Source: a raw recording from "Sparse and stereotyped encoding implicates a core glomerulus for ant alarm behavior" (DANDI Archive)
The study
The authors image odour-evoked calcium signals in the antennal lobe, the brain's first smell centre, of living clonal raider ants (Ooceraea biroi), and ask how alarm pheromones are represented across glomeruli and how alike this is between individuals.

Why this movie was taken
It is one of many recordings in which ants received alarm pheromones, general odorants or paraffin oil (negative control). Here a worker aged 98-104 days got the alarm pheromone 4-methyl-3-heptanol (0.75%) from 2.3 to 7.3 s. GCaMP6s in olfactory sensory neurons (ObirOrco-QF2, 15xQUAS-GCaMP6s) brightens as calcium rises. Right antennal lobe; up is lateral, right is anterior, but the picture may be rotated or mirrored. Left panel: fluorescence, fixed contrast, dim planes brightened. Right panel: largest dF/F among planes against the first two volumes, black 0% or less to white +150%; falls are not shown, and movement or depth drift can cause speckle, patches or bright edges. Each frame is a maximum projection of 8 of 33 planes (35-140 µm deep, 15 µm apart), so depth is lost. 40 frames, about 1.2 s apart, 0-47.18 s; 0.385 µm per pixel. Sideways shifts were corrected per plane; bleaching was not. Not chosen for what it shows; it may be uneventful.

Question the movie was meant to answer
Does calcium in the sensory axons change around the odour pulse, and if so where, when and for how long?

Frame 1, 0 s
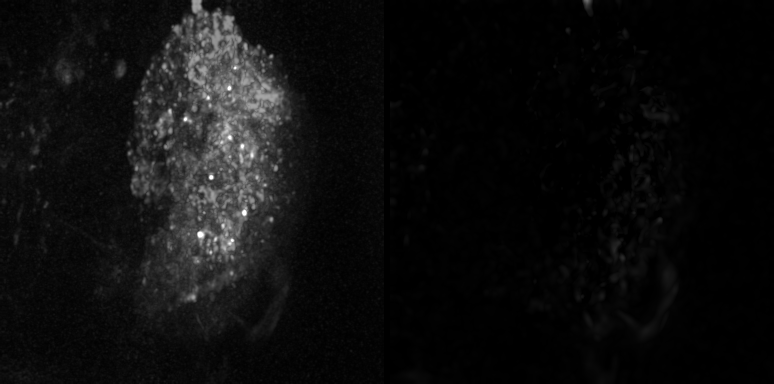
The olfactory sensory neurons are at or near rest here, before the odour arrives. Their axons run from the antenna into the antennal lobe and end in glomeruli, compact knots of neuropil where they synapse onto projection neurons and local interneurons. In insects, neurons expressing the same odorant receptor generally converge on the same glomerulus, and this ant has about 500 of them. Each receptor works with the co-receptor Orco, whose promoter drives GCaMP6s here, so the signal reports the sensory axons and not their postsynaptic partners.

When an odour opens the receptor channels, spikes travel to the terminals and voltage-gated channels admit calcium, which triggers transmitter release. The experiment asks which terminals do this for 4-methyl-3-heptanol, a pheromone ants release to alarm nestmates.

Resting GCaMP6s already outlines the lobe as densely packed, granular axon terminals, with rounded glomerulus-like clusters along one margin; overlapping depths hide most borders. The few very bright, compact dots may be reporter aggregates or autofluorescent granules, plausible in an ant about 100 days old. The dF/F map is almost empty, as expected because this volume helps define the baseline, so its faint speckle and curved edge are not evidence of activity.

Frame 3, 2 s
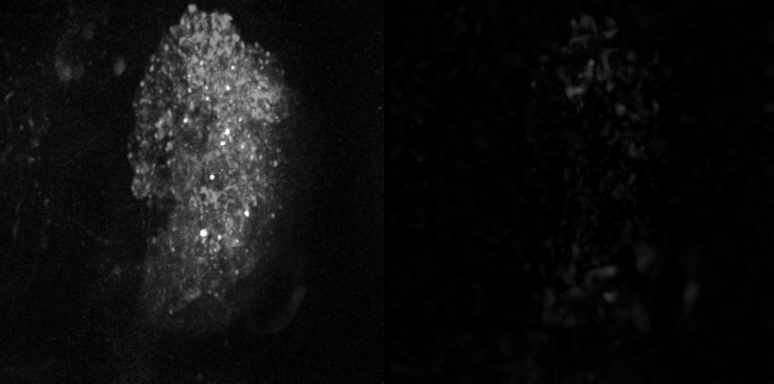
The sensory axons show no convincing calcium response yet, and none is expected. The valve opened at 2.3 s, so this volume falls right at odour onset. Vapour must still travel down the tubing, reach the antenna and enter the sensilla, and receptor current must build into spikes before terminals admit calcium. GCaMP6s then adds its own rise time. In other recordings made this way, including two from this worker, compact responses first appear about 4-5 s after the nominal valve time.

What changed instead fits tissue movement, and most of it came before the odour. Between 0 and about 1 s the whole lobe shifts more than usual for this preparation: a bright tip at one end largely retracts, the curved structure beyond the other end moves, and granules swap in and out of view. The curved structure settles by 2 s, while the glomerulus-like clusters keep their resting brightness. The baseline therefore averages two mismatched tissue positions, so the crescents and flecks at both ends of the lobe can look positive without any calcium change. No whole glomerulus fills in as its converging axons should if they fired together. The brain was probably nudged in depth by muscle contraction or haemolymph pumping, though a very weak early response cannot be excluded.

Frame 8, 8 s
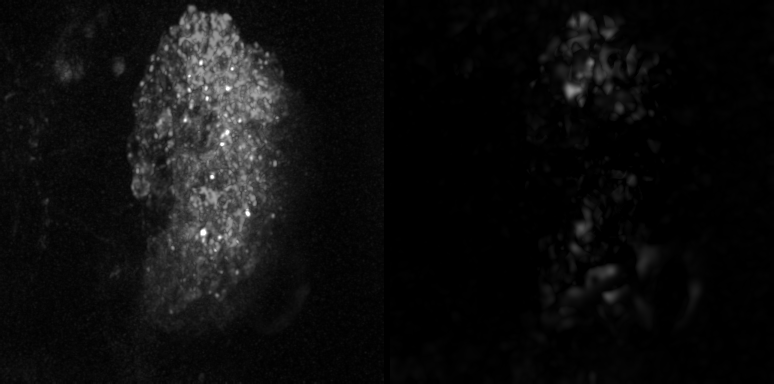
A few sensory terminals may be responding to the alarm pheromone, but the lobe as a whole is not. The candidate with the better timing is the weaker one: an elongated, glomerulus-sized patch farther along the lobe, beside a very bright granule. It is nearly absent at 2-4 s, emerges from about 5 s and reaches roughly 40% above baseline by 8 s, and the resting signal at the same spot brightens too. A delay of several seconds is what this preparation gives, because in two other recordings from this worker compact responses appear at about 6-7 s. Steady filling of a fixed spot is what converging axons would give if calcium entered faster than it was pumped out.

The stronger patch, toward the nominally lateral end, is harder to read. It already had about 40% of its 8 s strength at valve opening, before any odour could act, then paused and rose again from about 6 s. That second rise could be calcium, but other spots at the same end climb with it. Arcs at the far end and the curved structure outside the lobe stepped up by 2 s and then changed little, which fits a displaced baseline rather than firing. The valve closed at 7.3 s, too recently to judge offset.

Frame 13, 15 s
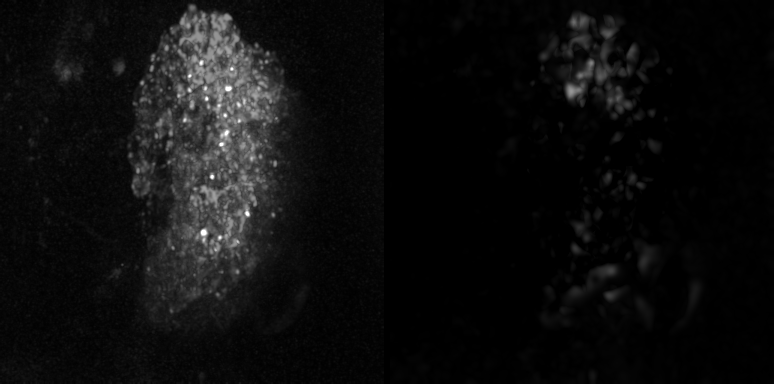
The two candidate groups of sensory terminals now part ways, and the weaker one behaves more like an odour response. The elongated patch farther along the lobe is brightest at about 8 s, dips by 11 s, partly recovers at 12 s and has lost about half its rise by 15 s. Slow decline is expected here: in two other recordings from this worker, odour responses still held about three quarters of their peak at this time. Lingering vapour, slow calcium clearance and GCaMP6s's own decay could all contribute.

For the same reason, the persistence of the stronger patch near the nominally lateral end is not evidence against calcium in itself. Its course is: it weakens just after the valve closes and then climbs back to its 8 s level by 15 s, while the tissue arcs around it stay positive. That fits a slow depth shift better than one brief pulse of firing. Beside it, a cluster of small granules brightens abruptly at 13-15 s, too late for an ordinary odour-onset response and accompanied by new flecks along the lobe. Continued drift probably explains it; delayed or spontaneous activity remains possible.

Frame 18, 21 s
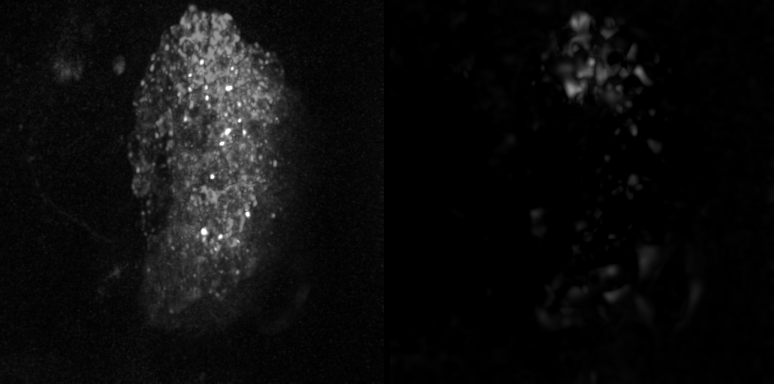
The sensory terminals near the nominally lateral end brighten further instead of recovering, which points to tissue movement. The patch there passes its 8 s level and peaks at about 17 s, some 10 s after the valve closed, then slips back to roughly that level by 21 s. Responses in other recordings from this worker peak at about 8-11 s and have lost roughly half their strength by 21 s, so a second, higher maximum this late is not what one odour pulse should produce. The weaker patch farther along the lobe does keep fading, to about a fifth of its peak, as a small response would.

The granule cluster beside the first patch peaks at about 15-16 s, then loses its separate grains and becomes a softer blob by 21 s, as granules leaving the sampled depth would. Flecks along the lobe thin out and the arcs at its far end weaken, while a small pair of spots appears at the lobe's margin from about 17-18 s and persists. A thin fibre outside the lobe becomes clearer over the same seconds. Such opposite changes in separate structures suggest a slow depth shift or deformation of the brain rather than a second wave of axonal activity.

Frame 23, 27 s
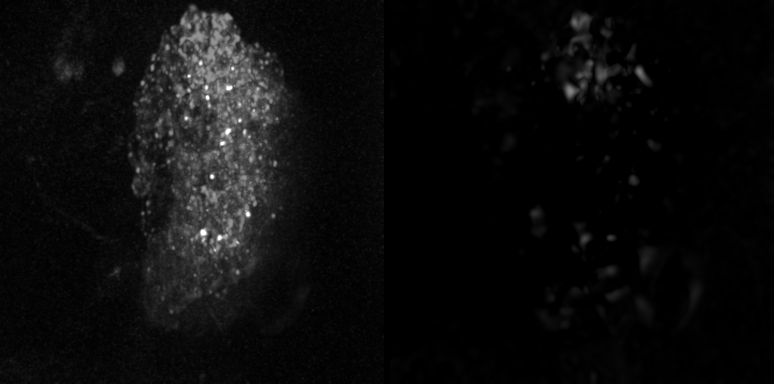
The sensory axons show no new odour-locked activity, and the apparent signal across the lobe is fading slowly. The patches near the nominally lateral end stay in place and are only modestly dimmer by 27 s, almost 20 s after the valve closed, with the soft blob among them fading most. Very late calcium clearance could look like this, but flecks along the lobe and arcs at its far end weaken over the same seconds. The lobe's resting pattern grows no more like its starting one, so a return to the starting depth does not explain the fading. The whole lobe dims by a few per cent in this interval, so bleaching probably contributes, along with continued drift.

One small spot does appear fairly abruptly at about 24 s, in the lower half of the lobe, and is still present at 27 s. It lies at the edge of the earlier, weaker patch and beside very bright granules, where a slight displacement can produce a large apparent rise. It comes some 17 s after the odour ended and fills no whole glomerulus, so local movement is likelier than a response, though spontaneous activity is possible. The paired spots at the lobe's margin persist.

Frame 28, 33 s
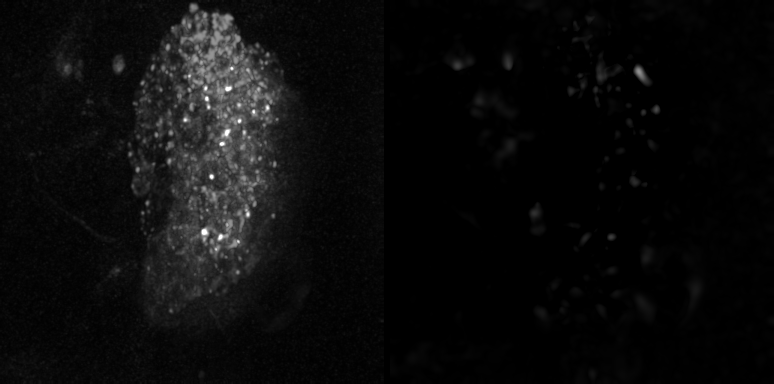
The patch group at the nominally lateral end now disappears in a way that fits brain movement, not calcium clearance in sensory axons. It holds through 30 s, drops at 31 s and is reduced to scraps by 33 s, 24-26 s after the valve closed. Odour responses in other recordings from this worker instead decline gradually and have already lost most of their strength by 27 s; they do not hold a plateau and then vanish within two volumes. As the patches go, the resting signal there abruptly becomes more like it was at the start of the recording, so the tissue at that end has probably slipped back toward its starting depth.

The slip is local. Two compact bodies outside the lobe brighten above baseline, diffuse tissue near them strengthens, and a row of granules along the lobe's opposite margin, emerging from about 29-30 s, becomes clearer, while the far end of the lobe shows no such return. The elongated edge spot and the paired marginal spots persist. Loss in one place with gain in another suggests the brain tilting or deforming. A small odour response hidden beneath it remains possible.

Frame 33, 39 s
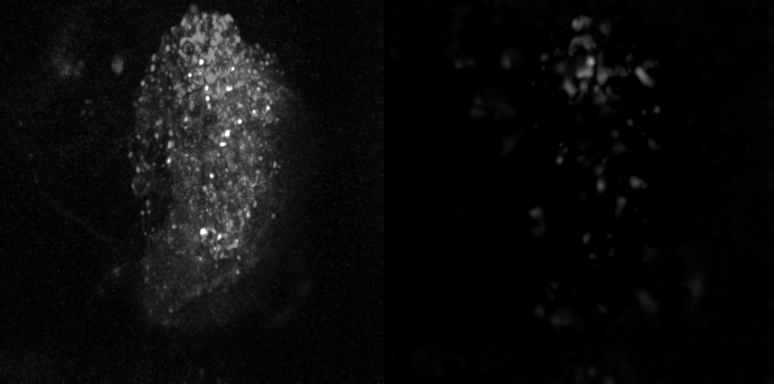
The sensory axons at the nominally lateral end brighten again, but this looks like the brain shifting once more rather than renewed olfactory firing. The rise starts at about 34-35 s, some 27 s after the valve closed, and builds through 39 s as a cluster of arcs, fragments and granules rather than one evenly filled glomerulus. Over the same seconds, the resting signal there changes texture and very bright granules become more distinct, as if different tissue were entering the sampled depths.

The two compact bodies outside the lobe, which brightened as the earlier patches collapsed, now dim, and the thin fibre beside the lobe fades. This reversal of the last exchange strengthens the case for tilting or depth drift, probably driven by muscle or haemolymph movement. More granules emerge along the lobe, including one fairly abruptly at 38 s, while the marginal pair persists. Spontaneous firing in some axons could contribute, but no odour-locked response is evident.

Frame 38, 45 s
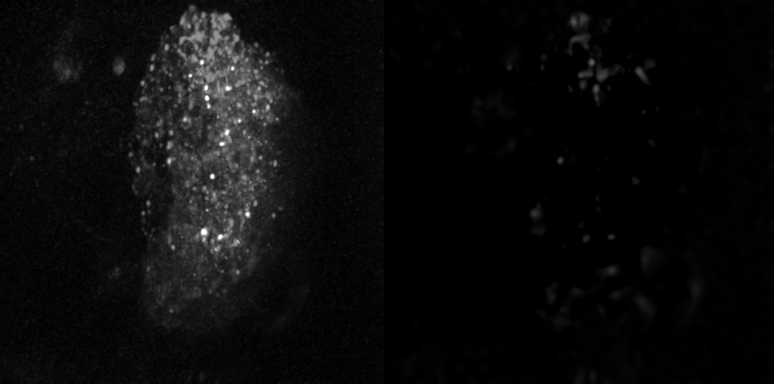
The brain appears to shift again, and the late brightening of the sensory axons largely collapses without the time course of calcium clearance. The cluster near the nominally lateral end holds through 41 s, then breaks into remnants at 42 s, about 35 s after the valve closed. Most flecks along the lobe fade within the same volume or two. Terminals of many receptor types would be unlikely to stop firing together so late, whereas one displacement could move them all out of the sampled depths. The resting signal there also moves part of the way back toward its starting pattern, as it did at the earlier collapse.

The opposite end of the lobe meanwhile regains irregular, streaky patches, clearest from 44 s. They are largely the arcs it had carried until about 31 s and lost by the late thirties, so tissue seen earlier has probably come back into the sampled depth. A calcium response would have no reason to redraw the same arcs so long after the odour. This exchange between ends favours tilting over bleaching, which could not produce the gains. The marginal pair and elongated edge spot persist, suggesting uneven deformation. No odour-locked response is evident.

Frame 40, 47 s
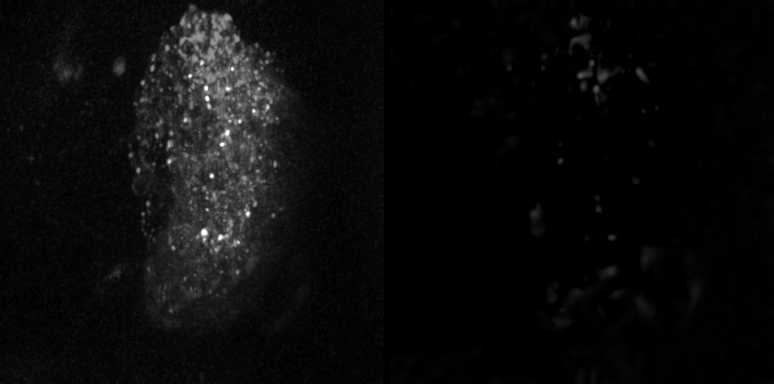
The sensory axons end the recording with no sign of a new calcium event, and the brain is only drifting slightly further. The remnants near the nominally lateral end keep their shapes and dim a little, while the streaks at the opposite end persist and partly merge into broader bands. A small fibre-like structure outside the lobe sharpens over the same two volumes, and two granules within the lobe become clearer, so slow tissue displacement is still the simplest reading. The marginal pair and elongated edge spot remain, now about 40 s after the valve closed.

Across the movie, only one site shows the expected sequence of a rise soon after odour onset and decay after offset: the weak, elongated patch that emerged from about 5 s, peaked at about 8 s and had mostly faded by 21 s. Its timing suits calcium in converging axons, but its size is no greater than changes that movement produced later in this lobe, so it remains a candidate. The stronger patch near the lateral end began before odour could act, peaked again at about 17 s and was lost abruptly, which argues against calcium. None of this shows that these neurons are insensitive to 4-methyl-3-heptanol: a weak response, or one between the sampled planes, could be missed.

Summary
Olfactory sensory axons carry odour-driven spikes from the antenna to glomeruli, where calcium entry triggers transmitter release. GCaMP6s reports that calcium in Orco-expressing neurons. At 0 s resting fluorescence outlined packed terminals and rounded, glomerulus-like clusters. The largest single shift of the lobe came between 0 and about 1 s, before the valve opened, so the baseline mixes two tissue positions and arcs at both ends stay positive afterwards. A weak, elongated patch along the lobe emerged from about 5 s, peaked at about 8 s at roughly 40% above baseline, and faded to about half by 15 s and a fifth by 21 s. A stronger patch near the nominally lateral end was already present at valve opening, rose to 8 s, dipped, peaked again at about 17 s and collapsed at 31-33 s as tissue there returned toward its starting pattern. Its region brightened again from 34-35 s, then broke up at 42 s as earlier arcs reappeared at the opposite end. Except perhaps for the weak patch, these exchanges fit brain tilting or depth drift better than calcium entry and clearance.

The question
The movie answers only partly: it shows no secure odour-locked calcium change, and one weak candidate. That candidate is the elongated patch in the 8 s frame. In two other recordings from this worker, compact responses begin at about 6-7 s, peak at about 8-12 s and fade over some 20 s, so a start near 5-6 s and a decline through 21 s are plausible for calcium. Movement later in this lobe produced changes as large, so it is not proven. The stronger patch fails on timing: it began before odour could act, peaked again 10 s after the valve closed and vanished within two volumes. Persistence beyond a few seconds is not in itself against calcium here. In one of those recordings the same dose of the same pheromone brightened a compact spot by about 110%; the corresponding region here stays nearly flat, so that response was absent, between sampled planes or shifted out of depth. Sparse responses are expected: in other ants only a few of about 500 glomeruli respond to alarm pheromones [PMC11265976]. Insensitivity to 4-methyl-3-heptanol is not shown.

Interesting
1. Very bright granules stay as bright at the end as at the start, while the rest of the lobe dims by about a quarter, so it looks more punctate by 39-47 s. Granules might be reporter aggregates or age-related autofluorescent pigment that bleaches less than axonal GCaMP6s, though new depths entering view could contribute. Confidence in their identity is low. Test: image young, old and reporter-free ants, with spectral or lifetime measurements.

2. Compact bodies and a thin fibre lie outside the lobe. Sensory neuron cell bodies sit in the antenna, so these could be stray axons, reporter expression in other cells, or autofluorescent trachea or glia. Their presence is clear; their identity is not. Test: fixed tissue stained for GCaMP, Orco and nuclei.

3. The lobe deforms unevenly and in abrupt episodes, at 0-1 s, 31-33 s and 42 s. Muscle contraction or haemolymph pumping is moderately likely. The first and largest episode preceded the odour, so it cannot be an alarm reaction to this pulse; an alarm-evoked part later is speculative. Test: film the antennae and body during repeated odour and paraffin oil trials, with dense depth sampling and a calcium-insensitive reference marker.

